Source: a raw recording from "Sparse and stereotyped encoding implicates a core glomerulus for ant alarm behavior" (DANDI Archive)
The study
The authors give single odours (ant alarm pheromones, general odorants or paraffin oil as negative control) to living clonal raider ants (Ooceraea biroi). They ask how alarm pheromones are represented across the glomeruli of the antennal lobe, the brain's first smell centre, and how alike this is between individuals.

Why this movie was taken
It is one of many recordings, from the general odorant set. A 60-day-old worker receives 48% 3-hexanone from 2.3 to 7.3 s. GCaMP6s is expressed in olfactory sensory neurons, whose axons end in the glomeruli; it brightens as calcium rises. The right antennal lobe is shown, captioned up lateral, right anterior, though the picture may be rotated or mirrored. Left panel: fluorescence, with dim planes brightened. Right panel: rise over the first two volumes, black (0% or less) to white (+444%); falls are not shown, and movement or depth drift can cause speckle, patches or bright edges. Each frame is a maximum projection of 8 of 33 planes (35-140 µm deep), so depths are merged. Sideways movement was corrected plane by plane; bleaching was not. 40 frames, about 1.2 s apart, 0-47.18 s; 0.385 µm per pixel.

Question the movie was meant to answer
Does calcium in the sensory axons change around the 3-hexanone stimulus and, if so, where, when and for how long?

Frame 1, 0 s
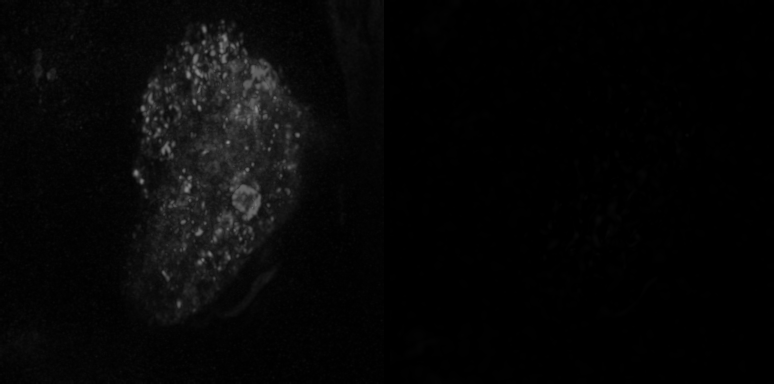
The ant's antennal lobe is in its resting state, with no odour yet delivered. Olfactory sensory neurons in the antenna send axons here, and in insects generally, axons carrying the same receptor tend to converge on one glomerulus, where they synapse onto projection neurons and local interneurons. The clonal raider ant has about 500 glomeruli, packed closely together. When an odorant opens receptor channels, spikes travel down the axons and calcium enters their terminals through voltage-gated channels. GCaMP6s reports that presynaptic input, not the output of the lobe.

At rest the axon terminals already give a dim glow that fills the lobe and outlines it against the unlabelled surroundings. One rounded, brighter unit, about 15 µm across in the lower half, is probably a single glomerulus with dense axons or higher resting calcium. The many bright puncta are probably axon varicosities or indicator aggregates; brightness alone cannot tell expression from activity, and merged depths hide most glomerular borders.

The change map is almost empty, as expected for a volume that is itself part of the baseline. The experiment now asks whether 3-hexanone, a volatile ketone arriving at 2.3 s, recruits a few glomeruli, many, or none.

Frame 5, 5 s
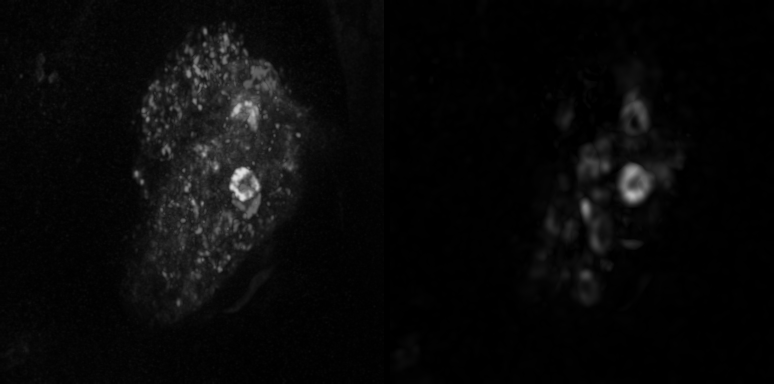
The ant's sensory axons are now responding to 3-hexanone, and calcium is rising in a restricted set of glomeruli. The lobe showed only faint speckle around odour onset. By 3.6 s, about 1.3 s into the stimulus, one glomerulus had clearly brightened and a second, nearer the upper end, weakly. By 4.8 s both are much stronger. The continued climb probably combines sustained receptor-driven spiking, calcium build-up in the terminals and GCaMP6s's slow kinetics.

The strongest responder lies beside, and partly over, the unit that was bright at rest, which persists as a dimmer crescent and shows little rise. Resting brightness therefore did not mark the main responder.

Both strong responders are rings with weaker centres, fitting axon terminals concentrated in the glomerular rim, as in honeybees. Several weaker, rounded patches have also appeared, probably less sensitive inputs. Because the puncta have shifted too, some faint patches and the thin crescent may reflect movement.

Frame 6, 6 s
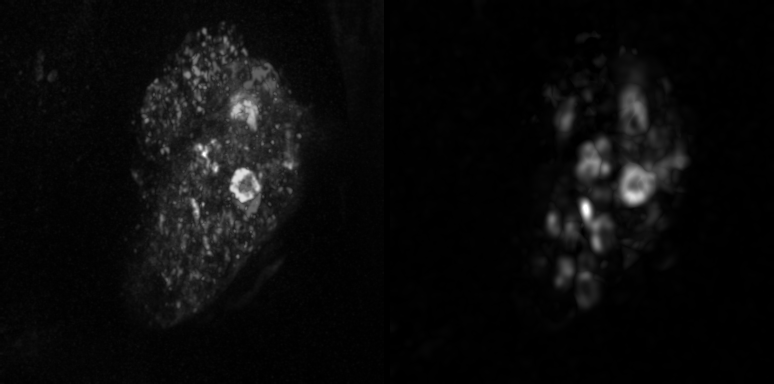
With 3-hexanone still flowing, calcium input to the ant's antennal lobe is broadening: weaker glomeruli are catching up while the early strong responder brightens only modestly. A small, elongated unit near it now shows the largest relative rise, although the ring remains brighter in raw fluorescence, so a low resting signal may contribute to that ranking. The neighbouring cluster of rounded units has also strengthened, as have several patches toward the lower end, including one barely detectable before.

These patches grew in place with rounded borders, so most are probably real inputs. The thin crescent vanished, which supports movement as its cause. The upper responder now extends beyond its ring, through either an overlapping second glomerulus or a depth shift.

The staggered rise probably reflects receptors of lower sensitivity or slower calcium accumulation. The early ring's slowing could be receptor adaptation, presynaptic inhibition or indicator saturation. Much of the lobe stays dark, so recruitment is wider but still selective.

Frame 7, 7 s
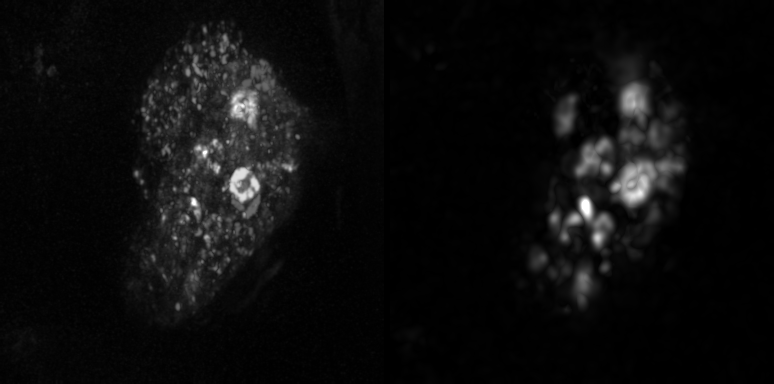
Calcium input to the lobe is still climbing in nearly every responding unit as the odour pulse ends, so the recruited axons show no overall sign of fatigue after about 5 s of 3-hexanone. The upper responder gains most among the strong inputs, rising by more than half since 6.0 s and becoming more compact, while the main ring gains about 15%. The small elongated unit remains the largest relative responder and has strengthened; its peak is already above the +444% that can be shown. Weak signal has spread among the glomeruli between the upper responder and the main ring, and toward the adjacent lobe edge. Continued receptor drive probably causes this, with GCaMP6s's slow kinetics smoothing any early adaptation.

Not every change is neural. The main ring's centre has partly filled, and toward the lower end one patch has faded while another has appeared nearby. Puncta across the lobe rearranged at the same time, so the tissue probably shifted in depth. Ring shape thus depends partly on which planes are sampled, making the rim-innervation reading less secure. The main glomeruli stayed active through this shift, which supports a real calcium response.

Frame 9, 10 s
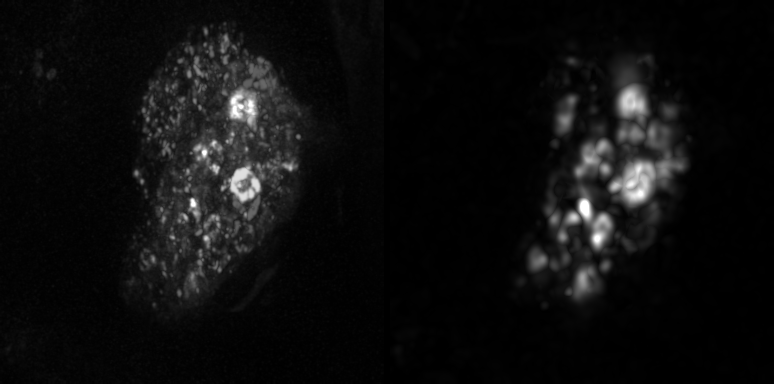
The recruited axons go on gaining calcium after the odour valve has closed. By 9.7 s, about 2.4 s past the end of the pulse, the mean rise across the lobe is about a quarter higher than at 7.3 s and the highest so far. The upper responder has gained about 30%, the unit below the elongated one nearly 40% and the main ring about 13%. The elongated unit still leads, with its peak beyond the displayed range, and the patches toward the lower end and the glomeruli between the main ring and the upper responder are stronger too.

GCaMP6s alone would delay the decay, but a continued climb suggests calcium is still entering faster than it is cleared. Likely reasons are ketone lingering in the air stream or antennal sensilla, or receptor neurons firing beyond the pulse; these frames cannot separate them.

The same set stays active, so the odour's spatial pattern outlasts delivery. A flare in the central cluster at 8.5 s vanished by the next volume as puncta there shifted, so it was probably movement. Faint curved outlines below the main ring are probably movement too.

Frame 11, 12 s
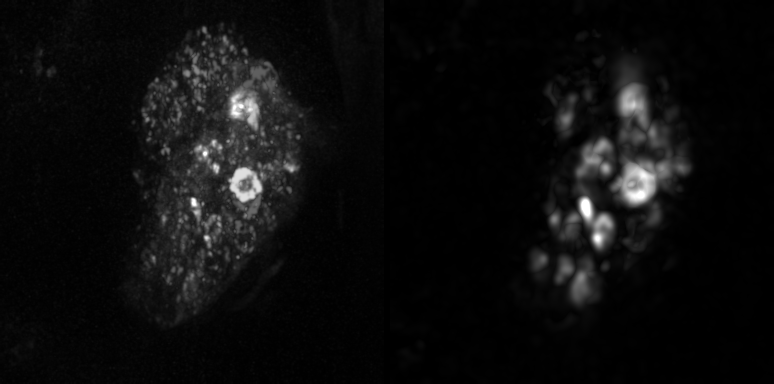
Calcium is starting to fall in some of the weaker inputs, while the strongest responders hold theirs almost 5 s after 3-hexanone ended. The clearest evidence comes by 10.9 s, before the tissue moved again: the glomeruli between the upper responder and main ring, the patch near the opposite upper edge and patches toward the lower end had dimmed slightly. The main ring, small elongated unit and unit below it stayed bright.

Residual ketone could produce this split if it still drives the most sensitive receptors but no longer the less sensitive ones. Longer firing or slower calcium clearance in the strong inputs, or indicator saturation hiding an early decline, would look similar.

By 12.1 s the puncta had rearranged, so the new rounded patch near the lower end and the speckle near the upper edge are probably depth shift. The main ring again shows a bright rim and weaker centre, which modestly strengthens the rim-innervation reading.

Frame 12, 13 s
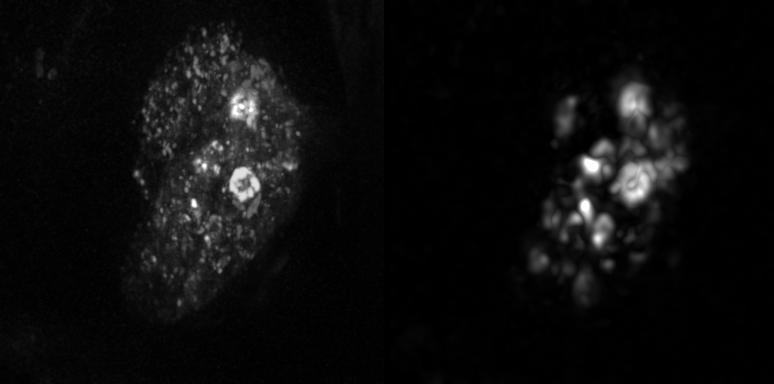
The strong sensory inputs are still holding raised calcium about 6 s after 3-hexanone ended, though the first hint of decline may now be reaching some of them. The main ring and the small elongated unit show a relative rise about a tenth lower than at 12.1 s and the unit below is down by about 14%, while the upper responder is slightly higher. Slowing receptor firing and calcium clearance would produce the losses, but the tissue also moved: puncta rearranged across the lobe and the main ring's rim now looks broken into segments. One volume cannot separate decay from a different depth being sampled, and the opposite change in the upper responder favours depth for at least part of it.

The same movement probably explains the intense flare in the central cluster. Bright puncta shifted there, as they did at 8.5 s, and its neighbours did not brighten with it, so a new burst of axonal input is unlikely. Patches toward the lower end are weaker, including the one newly seen at 12.1 s, and the upper-edge speckle has gone, which fits the earlier depth-shift reading.

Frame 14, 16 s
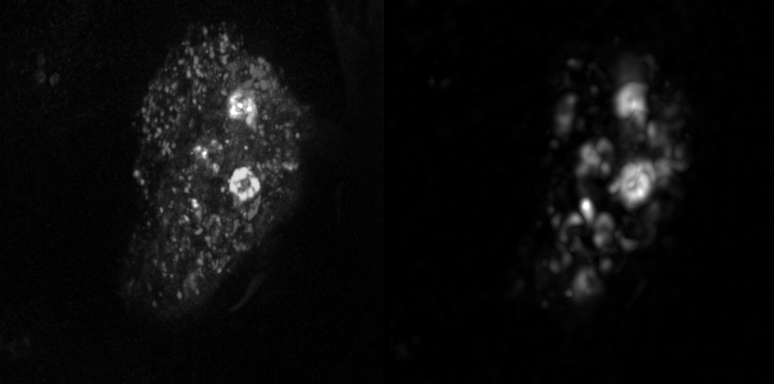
The main ring and upper responder still hold strong calcium about 8 s after 3-hexanone ended, while several weaker inputs continue to subside. The main ring has barely changed since 13.3 s but has not regained its 12.1 s level, staying about a tenth below it. Either a small real decay or a change in the planes sampled since 12.1 s could account for that. The unit below the small elongated one has dimmed over two volumes, and the glomeruli between the main ring and upper responder have largely faded. The elongated unit stays bright but looks slightly narrower.

This widens the apparent split between strong and weak inputs, as expected if residual ketone or prolonged firing sustains the most responsive axons; saturation could still hide a modest fall in them.

Depth drift contributes too: a strand outside the lobe came into view, and puncta rearranged. The central flare persisted at 14.5 s, then vanished as its puncta shifted, leaving the cluster's moderate, rounded responses, which supports a movement origin.

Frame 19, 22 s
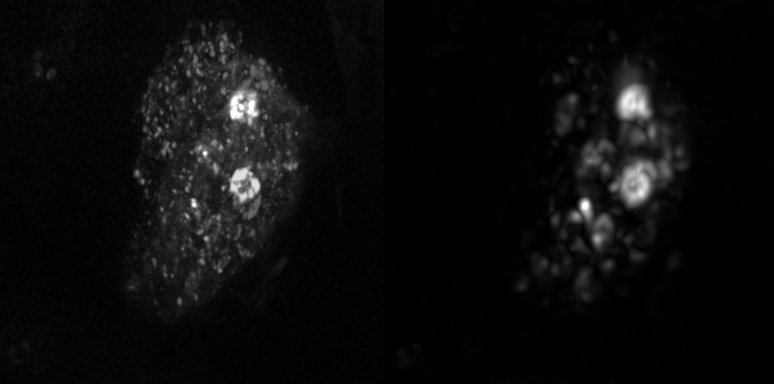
The strongest sensory inputs still hold raised calcium about 14 s after 3-hexanone ended, while much of the weaker activity slowly drains away. The main ring shows little net loss since 15.7 s, whereas the central cluster and the patch near the opposite upper edge have each dimmed gradually by about a fifth. GCaMP6s's decay alone is unlikely to bridge this gap, so calcium is probably still entering the terminals, driven by residual ketone or persistent receptor firing; unusually slow clearance remains possible.

The upper responder has brightened by about a quarter. With no odour flowing this could be drive that is still building, but its outline filled out as the puncta pattern began to change, so drift toward planes that cut more of it is at least as likely.

The weak inputs are not fading uniformly either: signal is again visible between the upper responder and main ring, so its earlier disappearance was probably partly a depth shift, not simply decay. A bright spot in the unit below the elongated one appeared at 16.9 s and then weakened. The elongated unit lengthened at the same moment and puncta shifted nearby, so movement is a likelier cause than renewed axonal input.

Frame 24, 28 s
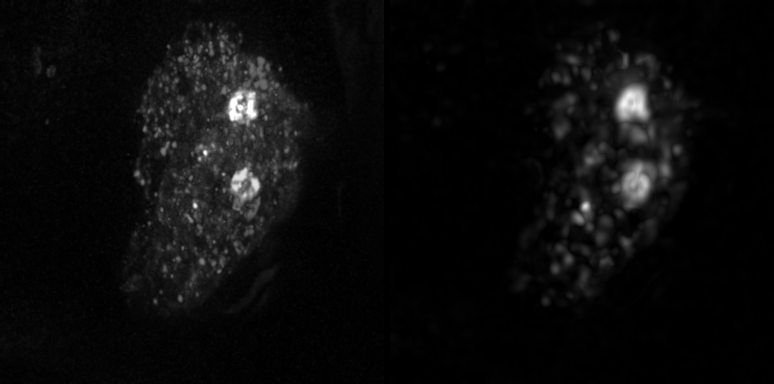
The two strongest inputs are still raised 20 s after 3-hexanone ended, but slow tissue drift now limits what can be said about their calcium. The main ring has lost about 15% of its relative rise since 21.8 s, and its rim has become broken, while the upper responder holds steady. Over the same volumes the pattern of puncta outside the responding glomeruli has moved steadily away from the one seen before the odour, so different planes are being sampled.

The ring's loss may therefore include real calcium clearance, but it cannot be read as a selective decline: a glomerulus sliding partly out of the sampled planes would dim in the same way, while its neighbour at another depth could be spared. Bleaching alone would not readily spare one of the two.

The small elongated unit has shrunk to a dimmer spot and no longer leads, and the unit below it and the central cluster have also weakened. Calcium clearance is expected in these weaker inputs, but drift may exaggerate their losses. Fine speckle spreading at both ends of the lobe from about 24 s, as puncta rearrange, is more likely depth drift than new recruitment.

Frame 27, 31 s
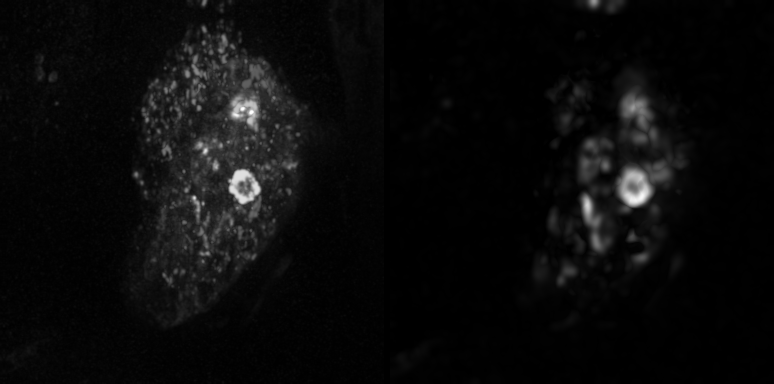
The axons of the main ring still hold high calcium about 24 s after 3-hexanone ended, which the ant's tissue drift had been hiding. Little changed until 30.2 s. Then, by the next volume at 31.5 s, the main ring regained a complete bright rim and dark centre, while the upper responder dimmed by about half. The elongated unit, the unit below it and the rounded central cluster reappeared, puncta rearranged across the whole lobe, and new tissue entered beyond its upper end.

Such abrupt, opposite changes, long after the odour, fit a sudden depth shift far better than renewed firing, perhaps caused by muscle contraction or a pulse of haemolymph. The puncta now resemble those seen before the odour and at 16.9 s, so the shift has brought the lobe back near its original depth.

That allows a fairer comparison with 16.9 s. The main ring is almost as bright as then, whereas the elongated unit, the unit below it and the central cluster reach only about two thirds of their former rise. Calcium has thus probably been cleared from the weaker inputs while the ring's axons held theirs. The end-of-lobe speckle has largely gone, supporting drift as its cause, and the returning ring strengthens the rim-innervation reading. Whether the upper responder's calcium has fallen cannot be judged here.

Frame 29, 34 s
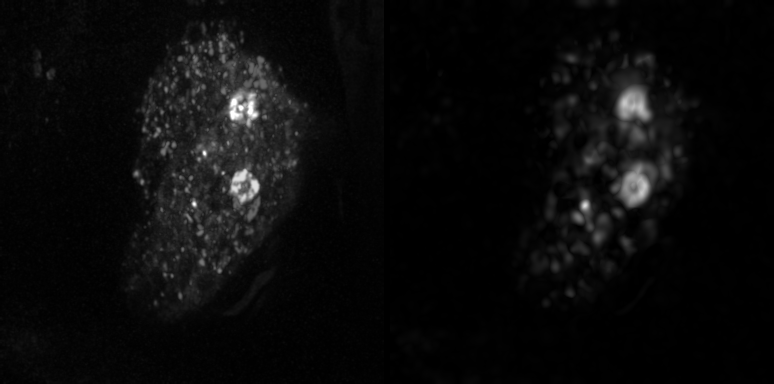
Both of the ant's strongest sensory inputs still hold raised calcium about 26 s after 3-hexanone ended, while the weaker inputs have lost much of theirs. The clearest evidence is at 32.7 s, when the puncta again matched those seen during the early response. The main ring and the upper responder, which had begun to recover, were then within about a tenth of their rise at 16.9 s. The elongated unit, the unit below it and the central cluster had only about half. Because these units were compared at nearly the same depth, most of that difference is probably real calcium clearance. Lingering ketone, prolonged firing or slow clearance could all maintain the two strong inputs.

By 33.9 s the upper responder had brightened further, the main ring had dimmed and its rim had broken into segments again. The elongated unit shrank to a spot, speckle returned to both ends of the lobe, and the tissue beyond its upper end largely disappeared. This looks like the tissue sliding back toward the depth it had before 31.5 s. With no new odour, such a reversal fits a transient displacement better than renewed firing in one set of axons and sudden decay in another. The upper responder's earlier drop was therefore probably mostly movement.

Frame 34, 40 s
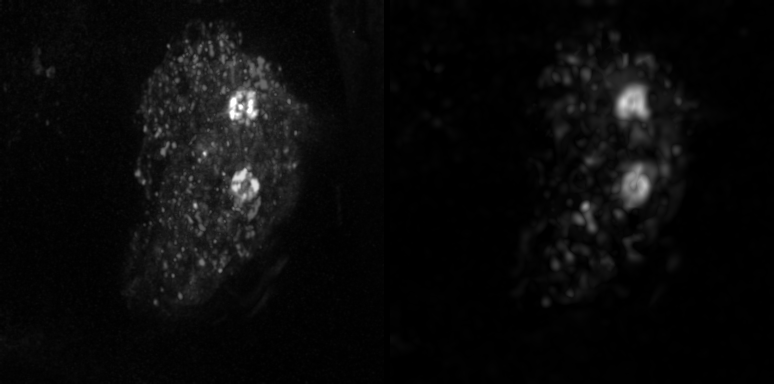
Both strong sensory inputs still hold raised calcium about 33 s after 3-hexanone ended. Since 33.9 s the upper responder has changed little and the main ring is slightly dimmer. Compared with 28-29 s, when the puncta pattern was similar, the upper responder is down by almost a fifth and the ring by about a tenth, so a slow decline may have begun in both. Bleaching could contribute, since non-responding parts of the lobe have dimmed by about 3%, but it cannot create the persistence. Such a long tail also far exceeds GCaMP6s's own decay, so calcium is probably still entering the terminals through lingering ketone or continued receptor firing, or being cleared unusually slowly.

The weaker inputs look fainter overall, including the central cluster and the unit below the elongated one, which fits slow calcium clearance. Their decline is not steady, however: they dimmed by 36.3 s, partly recovered at 38.7 s, then dimmed again. The elongated unit's bright spot and the strand outside the lobe fluctuated at the same times, so small depth shifts account for at least part of this. The main ring's slight loss, with its rim still segmented, is open to the same doubt.

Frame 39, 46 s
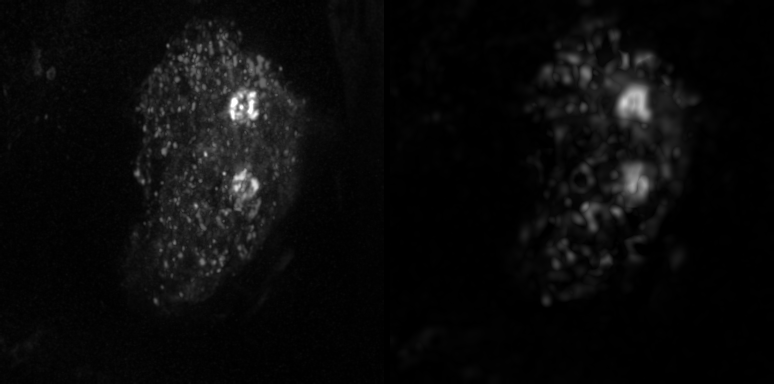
The upper responder's sensory axons still hold raised calcium about 39 s after 3-hexanone ended, little changed since 39.9 s, so this input has not returned to rest as the recording nears its end. The movie therefore gives only a minimum duration for it.

The main ring still shows a clear rise but looks weaker. It was briefly rounder and more complete at 41.1 s; from 42.3 s it dimmed and became a streaked wedge. Calcium clearance in its terminals may contribute, but the change in shape points to different planes being sampled. An apparent decline here was reversed once before, between 30.2 and 31.5 s, so a selective loss of axonal input remains unproven.

Speckle has strengthened at both ends of the lobe, and a small, dark-centred outline has emerged mid-lobe as puncta shifted. Without a new odour, both probably reflect depth drift rather than recruitment of more glomeruli. The weaker inputs' decay is consequently still hard to measure here.

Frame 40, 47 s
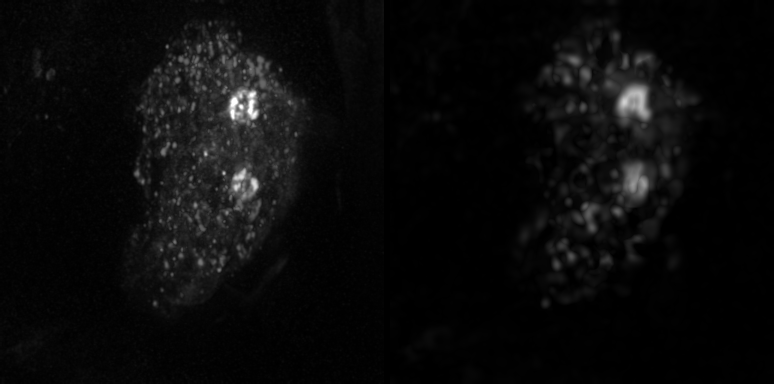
The ant's two strongest sensory inputs still hold raised calcium as the recording ends, almost 40 s after 3-hexanone stopped. Neither the upper responder nor the main ring, still a streaked wedge, changes appreciably in this last volume. The small dark-centred outline mid-lobe has already faded while both stay steady, which supports depth drift over late recruitment of another glomerulus.

Over the whole movie, 3-hexanone raised calcium in a restricted set of glomeruli, first clearly about 1.3 s after onset. Weaker inputs joined and later subsided, partly through clearance and partly through movement, while the two strong ones outlasted the recording, so their full duration is unknown. Lingering ketone, prolonged receptor firing or slow calcium clearance could sustain them. Measuring odour concentration at the antenna and the receptor neurons' spikes would help separate these. One trial cannot show whether this persistence is typical of 3-hexanone or of other ants.

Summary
In the clonal raider ant's antennal lobe, olfactory sensory axons bring odour signals into glomeruli, and GCaMP6s reports calcium in those axons rather than the lobe's output. At rest, axons glowed dimly, with one brighter unit. 3-hexanone began at 2.3 s. By 3.6 s one glomerulus had clearly brightened and a second, nearer the upper end, weakly; both were strong by 4.8 s. Weaker inputs joined through about 6-7 s, including a small elongated unit with the largest relative rise, while much of the lobe stayed dark. Calcium kept climbing after the pulse ended at 7.3 s, and the lobe-wide rise peaked at about 9.7 s. Weaker inputs dimmed from about 10.9 s. Depth drift repeatedly altered the picture, most abruptly between 30.2 and 31.5 s, when the lobe briefly returned near its original depth, and it had mostly drifted away again by 33.9 s. At 32.7 s, at nearly matching depth, the two strong inputs kept over 90% of their 16.9 s rise, but the weaker ones only about half. Both strong inputs remained raised at 47 s, though lower than at 29 s. Lingering ketone, prolonged receptor firing or slow clearance could sustain them.

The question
The movie answers this partly. Calcium rose after 3-hexanone in a restricted set of glomeruli: clearly at 3.6 s, strongly at 4.8 s, and more widely by 6-7 s. At 9.7 s about two fifths of the projected lobe had risen by more than 50%. The main ring, upper responder, elongated unit and central cluster are evident at 10 s and mostly still at 16 s. By 34 s most weaker inputs have fallen to about a third to a half of their 9.7 s rise, and at 47 s the two strong ones persist, giving a minimum duration of about 43 s from first detection. "Where" and onset are fairly clear, within 1.2 s sampling. Exact decay times are not, because depth shifts mimic gains and losses, falls are not displayed and the elongated unit's peak exceeds the displayed range until about 22 s. A second 3-hexanone trial listed for the same ant shows a similar, long-lasting pattern. Isopropanol in the same ant raised only about 1% of the lobe above 50% at 9.7 s, so a puff of any odour does not produce it. Paraffin oil was not examined.

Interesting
1. Two inputs stayed raised almost 40 s after odour ended, and signal was also still raised at 47 s in two other ants given 3-hexanone. Persistent input could prolong odour representation, or ketone may simply linger. In Drosophila, some odorants keep one receptor's neurons firing for minutes after a 0.5 s pulse, while other neurons responding to the same odorant stop (PMC4735300), so a receptor-specific tail is plausible. Confidence is high for persistence, low for cause. Measuring odour at the antenna with a photoionisation detector while recording sensilla would separate these.

2. Strong responders often looked like bright rims with weaker centres, and the main ring regained this form at 31.5 s. Sensory axons may occupy mainly the glomerular rim, as traced axons do in hornets (PMC5469875), leaving the core to other neurites. Confidence is moderate, since sampled depth changed the shape. High-resolution stacks of labelled axons, with synaptic and projection-neuron markers, would test it.

3. The unit brightest at rest showed little rise, although the main responder lay beside it. It may have dense axons, high indicator expression or spontaneous activity, with receptors insensitive to this ketone. Confidence is low to moderate because of overlap and movement. Depth-resolved imaging with an odour panel, plus a calcium-independent marker, would help.

